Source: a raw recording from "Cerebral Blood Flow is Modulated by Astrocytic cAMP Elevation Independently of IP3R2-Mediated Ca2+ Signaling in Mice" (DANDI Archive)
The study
Astrocytes wrap the brain's blood vessels. The authors ask whether a rise in astrocyte cAMP changes vessel diameter, and whether that needs calcium release through the IP3 receptor type 2. In test mice, cortical astrocytes carry bPAC, an enzyme that makes cAMP under blue light; other mice, such as this one, are comparisons.

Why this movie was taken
It is one of many recordings, from the control group for the bPAC mice. Male C57BL/6j mouse, 11 weeks, ketamine-xylazine anaesthesia; somatosensory cortex seen from above with a one-photon macroscope. A red calcium indicator in astrocytes brightens as calcium rises; vessels are dark and single cells are not resolved. Left: fluorescence, fixed contrast. Right: smoothed change from the first 14 s (mid-grey none, white brighter, black dimmer; -20% to +20%). A 25 ms blue-light pulse is expected at about 14 s, but its time is not stored or clearly visible here. The clip is an excerpt, 0 to 89.4 s, 150 frames about 0.6 s apart, each averaging 3 raw frames. Blood volume, movement and bleaching also change brightness; motion and bleaching are not corrected. Scale not recorded; the picture may be rotated or mirrored.

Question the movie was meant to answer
In a control mouse, does the astrocyte calcium signal or the appearance of the vessels change around the expected time of the blue-light pulse, and if so when and where?

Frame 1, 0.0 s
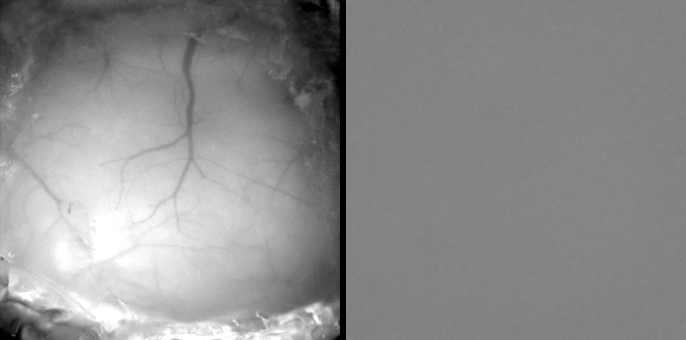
The cortical astrocytes in this anaesthetised mouse appear to be at rest, with no regional calcium surge under way: the change map is an almost uniform mid-grey, with neither tissue nor vessels standing out from the 14 s average that includes this frame. The fluorescence view looks down on the cortical surface, where a large pial trunk divides into finer branches. The vessels are dark because blood carries no indicator and haemoglobin absorbs light; form alone does not tell me whether the trunk is artery or vein. The glow between them pools light from many astrocytes, and the brightest patch probably reflects denser indicator or local optics rather than higher calcium.

Astrocyte endfeet ensheathe cortical vessels. In other work, transmitters acting on Gq-coupled receptors generate IP3, which opens type 2 receptors on the endoplasmic reticulum and raises calcium, while Gs-coupled receptors raise cAMP. Endfeet can then release vasoactive signals that relax or constrict the mural cells setting arterial diameter.

In test mice, blue light makes bPAC produce cAMP directly. This comparison mouse asks what the pulse, expected near 14 s, does without that manipulation: any later change would point to light, spontaneous activity, blood volume, movement or bleaching.

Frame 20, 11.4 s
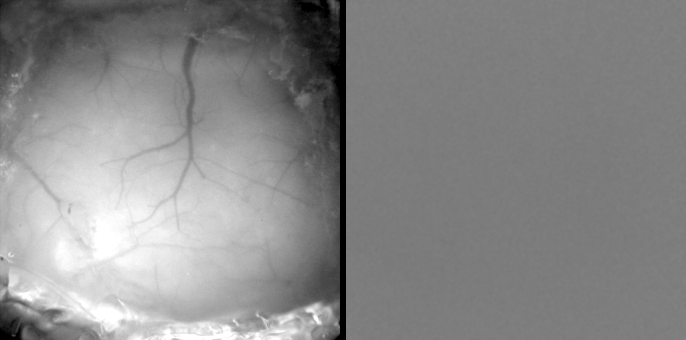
The astrocyte network stays at rest through the interval before the expected pulse. No patch of cortex brightens, and no calcium wave spreads from one territory to the next. The signal only sinks, slowly and everywhere, from just above the 14 s average to just below it: a loss of under one percent near the margins and around one and a half percent in the brighter central cortex. A fall this gradual, shared by the whole field and larger where more light is emitted, is probably mostly indicator bleaching; a slight fall in resting calcium or a small rise in blood volume could add to it, and one wavelength cannot separate them.

The pial trunk and its branches keep their course and width, and no lasting vessel outline emerges in the change map. Mural cell tone therefore seems steady at this resolution, with little tissue movement, though a small diameter change could be missed. Because the decline precedes the expected pulse, similar gradual dimming afterwards would not by itself indicate a response to light.

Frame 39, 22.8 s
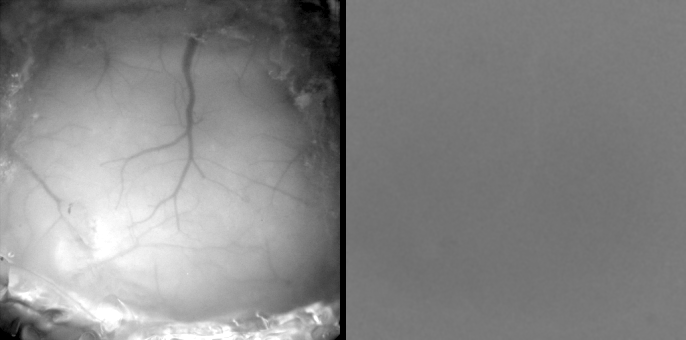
The astrocytes show no calcium surge through the expected pulse time and the roughly 9 s after it: no region brightens, no wave spreads, and the signal makes no step near 14 s larger than its ordinary frame-to-frame wavering. Without bPAC-driven cAMP, this is what you would expect if a brief blue flash barely disturbs astrocytes, although the pulse itself cannot be verified here.

The slow dimming continues, now about two percent below baseline over the central cortex and less toward the margins. Stronger illumination, or a smaller share of unbleached background light, could make bleaching greater in the centre; a modest rise in blood volume, absorbing more light, or a small fall in calcium remains possible.

The pial vessels keep their width, so the flash leaves no sign of the direct light-induced dilation that stronger blue light can cause in unmodified mouse arterioles (PMC5290324). A very faint paler line flickers along the main trunk at 12.0 s, before the expected pulse, and again near 16 and 22.8 s, a few tenths of a percent above the tissue beside it. Since it was present beforehand, it is not a response to light. The tissue does not shift sideways; a changing amount of blood in the trunk, or weaker dimming over this indicator-free vessel, is more likely.

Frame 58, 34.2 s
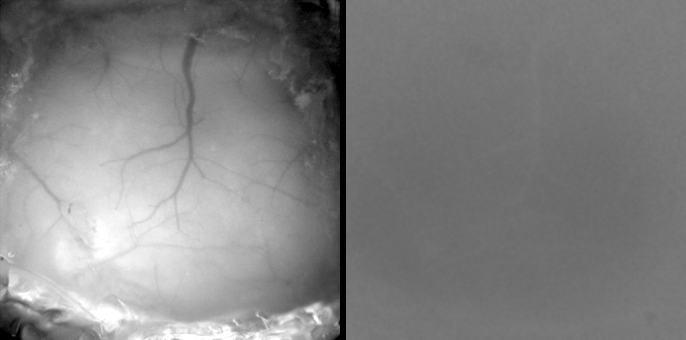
About 20 s after the expected pulse, the cortical astrocytes still show no calcium rise: no patch brightens and no wave spreads. If the pulse came on time, neither a prompt response nor one delayed by many seconds has appeared without bPAC.

The slow fall continues without a step, reaching roughly three percent below baseline in the central cortex on both sides of the trunk and less toward the margins. That steady course still fits bleaching best. A gradual rise in blood volume or a small fall in resting astrocyte calcium could contribute.

The pial vessels keep their course and their width to within about one percent. The paler trace along the trunk has two parts. It swings within seconds, clear at 30.6 s, nearly absent at 32.4 s and back at 34.2 s, but its average also climbs slowly, to about 0.2 percent above the tissue beside it. The slow part is what weaker dimming over the vessel would build up, since unbleached background light makes up a larger share of the signal there. The swings occur without sideways movement of the tissue and without matching changes in vessel width, so small changes in the blood filling the vessel probably cause them. No sustained constriction or dilation stands out.

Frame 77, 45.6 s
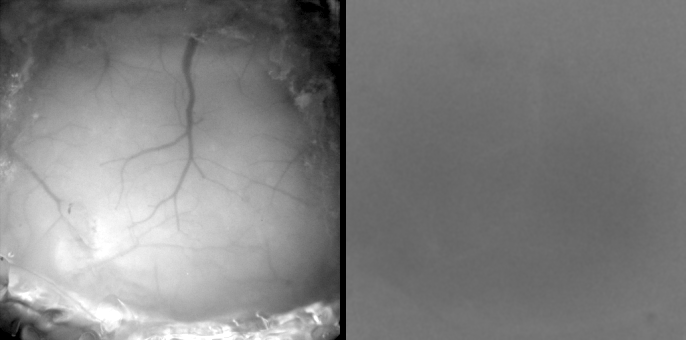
The cortical astrocytes stay quiet to about 31 s after the expected pulse: no patch brightens and no calcium wave crosses the cortex. Anaesthesia probably contributes to this silence. In other work, noradrenaline dominates the widespread astrocyte calcium signals of awake mice, and anaesthesia severely attenuates astrocyte calcium signalling (PMC9352348); xylazine, an alpha-2 agonist, would be expected to hold noradrenaline release down. The quiet therefore fits a flash with little effect without bPAC, but also a network that is hard to excite.

The signal keeps sinking gradually, to roughly four percent below baseline in the central cortex, very slightly deeper on one side of the trunk than the other and still less toward the margins. Continued bleaching remains the simplest reading, with slow changes in blood volume or resting calcium not excluded.

The pial vessels keep their branching, and any narrowing of the trunk is about one percent. The trunk's pale trace is weak at 36.0–36.6 s, recovers by 37.8 s, peaks at 40.8–42.0 s, when it also reaches a branch, and dips briefly at 42.6 s. Its average is still climbing. Small fluctuations in the blood held by the vessels, on top of a slowly growing difference in dimming, fit this better than tissue movement or a sudden constriction.

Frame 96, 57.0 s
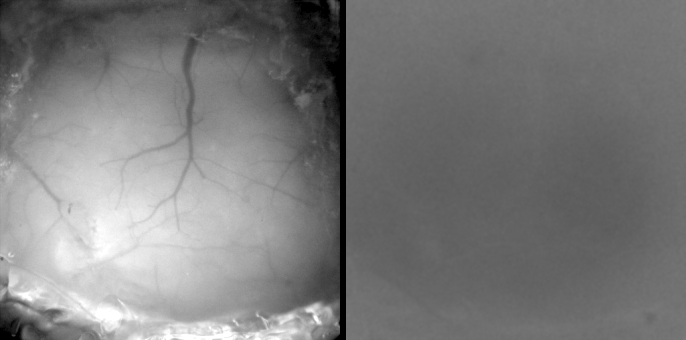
The astrocytes remain without a calcium surge to about 43 s after the expected pulse: no territory brightens and no wave spreads, so no late response has appeared in this mouse without bPAC.

The signal drifts down to roughly five percent below baseline, still gradually. The loss is deepest in a broad area on one side of the trunk. That area is not the brightest tissue. Because the map shows fractional change, denser indicator alone need not deepen bleaching; uneven illumination or different unbleached background is more likely. A slow local rise in blood volume or fall in resting calcium could add to it.

The pial vessels keep their branching, but the trunk's shadow is becoming slightly narrower, by about one and a half percent since the start. That change is gradual, has no onset at the expected pulse and is too small to see by eye. It could be a slight rise in mural cell tone or a slow drift in focus. The trunk's pale trace shows in trunk and branch at 47.4–48.0 s, weakens around 50 s, returns at 51.6 s and is weakest at 55.8 s; these quick swings do not change the vessel's width, so they do not show constriction or dilation.

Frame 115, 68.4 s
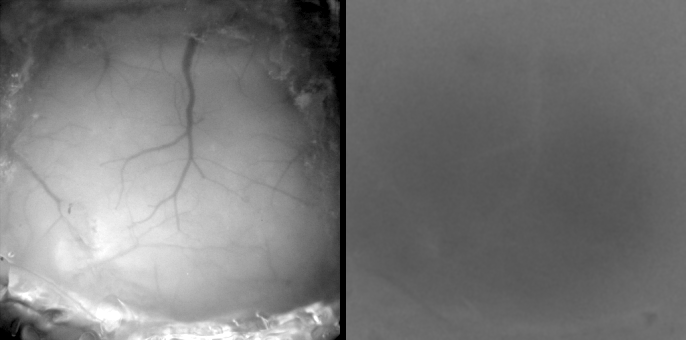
The astrocytes remain without a calcium surge to about 54 s after the expected pulse: no territory brightens and no wave spreads. The signal sinks to roughly six percent below baseline, still deepest on the same side of the trunk, with a second broad low area now clearer on the other side. Continued bleaching remains the likeliest main cause, with slow changes in blood volume or resting calcium unresolved.

The pial vessels keep their branching, and the trunk's shadow is now about two percent narrower than at the start. The pale trace is clear at 58.2–58.8 s, nearly vanishes at 61.2 s, is at its strongest so far at 63.6 s, fades at 66.0 s and partly returns by 68.4 s. At its peaks it reaches from the trunk into its branches and faintly marks a separate vessel near the margin. Trunk and branch swing together, yet neither the tissue's position nor the vessels' width follows. Sideways movement therefore does not explain the swings, and blurring by a focus shift would have widened the shadows. Shared changes in blood content fit better, on top of weaker dimming over vessels. The slow narrowing could be slight constriction or gradual focus drift.

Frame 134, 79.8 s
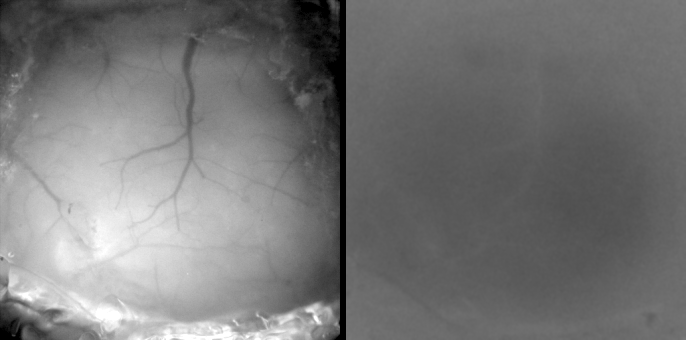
The astrocytes still show no calcium surge to about 66 s after the expected pulse: no territory brightens beyond a few tenths of a percent and no wave spreads. The signal sinks only slightly further, to roughly seven percent below baseline where it is deepest, on the same side of the trunk as before, and the field as a whole almost levels off. There is no new step or front, so continued bleaching remains the likeliest main cause, with slow changes in blood volume or resting calcium producing the unevenness in pace.

The trunk's shadow stays about two percent narrower than at the start. The pale trace weakens at 74.4 s, is clear along the trunk and branches at 76.2 s, weakens by 78.0 s and partly returns at 79.8 s. In other work, spontaneous vasomotion cycles at around 0.1 Hz (PMC11023696). These swings are faster and, unlike vasomotion, leave vessel width unchanged, so fluctuating blood content shared by trunk and branches fits better than diameter change or focus blur. Breathing could drive them, but frames 0.6 s apart cannot follow its rhythm reliably. Abrupt constriction or dilation is not shown.

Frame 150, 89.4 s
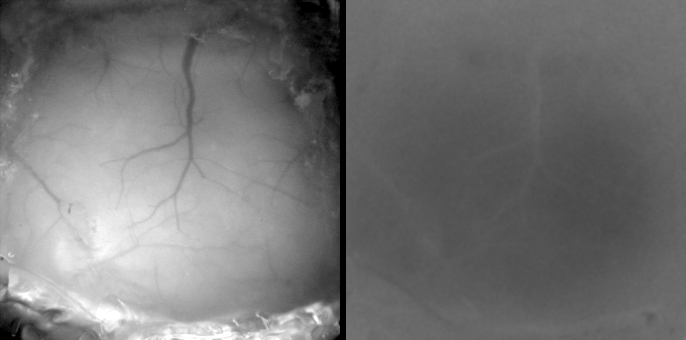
The astrocytes end the clip as they began, with no calcium surge: to about 75 s after the expected pulse, no territory brightens and no wave spreads. The signal reaches roughly eight percent below baseline where it is deepest, on the same side of the trunk. This decline began before the expected pulse and never visibly stepped, so bleaching remains its likeliest main cause.

The pale trace persists from 81.6 to 84.6 s, weakens to 87.6 s and is clear again at 89.4 s along trunk, branches and, faintly, the separate vessel near the margin. Its average is now about 0.6 percent. Quick swings in blood content therefore ride on a part that has grown slowly through the clip, as weaker dimming over vessels would produce. The trunk and a main branch also end with shadows close to three percent narrower than at the start. That narrowing is gradual and has no step at the expected pulse; slight constriction is possible, but a slow focus drift cannot be excluded.

Without bPAC, then, no light-locked calcium or vessel response is visible. The pulse is unverified, and the small slow narrowing cannot be assigned to mural cells from this movie alone.

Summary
Cortical astrocytes wrap vessels with endfeet. In other work, Gq-coupled receptors drive IP3-dependent calcium release and Gs-coupled receptors raise cAMP, and signals from the endfeet can alter mural cell tone and arterial diameter. In this control mouse without bPAC, under ketamine-xylazine, the astrocytes showed no regional calcium surge or spreading wave from 0 to 89.4 s.

Their signal instead sank gradually. The fall had begun before the expected pulse; where deepest, on one side of the pial trunk, it reached about two percent below baseline by 22.8 s, four by 45.6 s, six to seven by 68.4 s and eight by 89.4 s. Bleaching is the likeliest main cause, but rising blood volume or falling resting calcium could contribute.

The pial vessels kept their course. A pale trace in the change map flickered along the trunk from before the expected pulse, swung within seconds, and grew slowly on average to about 0.6 percent, reaching branches by 40.8–48.0 s and a separate marginal vessel by about 60 s. The swings left vessel width unchanged. Separately, the shadows of the trunk and a main branch narrowed gradually by close to three percent.

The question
No light-locked change is visible in this control mouse. Frames from 11.4 to 22.8 s span the expected pulse and show neither a calcium rise nor an abrupt step, only dimming that had already begun. Frames to 89.4 s show no delayed surge; a broad regional rise of two percent would have stood out. By contrast, a bPAC mouse recorded the same way brightens by about 28 percent over central cortex, peaking near 21.6 s. Two other anaesthetised control mice, and a second anaesthetised recording of this mouse, show only slow dimming.

The vessels do not dilate, although stronger blue light can relax arterioles directly in unmodified mice (PMC5290324). Their slow narrowing has no step at the pulse and is much smaller in the second recording of this mouse, so it is not a consistent response to the flash.

The movie answers partly: it argues against a large calcium or vessel response, but the pulse is unverified and bleaching could hide a small slow signal. One mouse without bPAC cannot test cAMP or the IP3 receptor.

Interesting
1. The vessels lose less signal than the tissue beside them, and their shadows narrow slightly. I am confident of both patterns but not their causes. Unbleached background light can explain the weaker dimming but not the narrowing, which could be slight constriction or slow focus drift. The quick swings look like changing blood content, since width does not follow. A plasma dye, haemoglobin reflectance imaging and a focus reference would separate these.

2. Cortex on the two sides of the trunk dims unequally, deepest on one side from 45.6 to 89.4 s. Uneven illumination or unbleached background is likely; a local rise in blood volume or fall in astrocyte calcium is possible. A calcium-insensitive red fluorophore, an illumination map and reflectance imaging would test this.

3. The astrocyte network stays silent for the whole clip, yet in an awake recording of the same mouse it surges repeatedly by roughly ten percent, once before the light. These cells and their indicator can therefore respond, and anaesthesia, which severely attenuates astrocyte calcium signals in other work (PMC9352348), probably accounts for much of the silence. Reduced noradrenaline is a likely link but is not measured here, and pooled light could hide events in single cells or endfeet. Two-photon imaging of endfeet, and locally applied noradrenaline under anaesthesia, would test this.

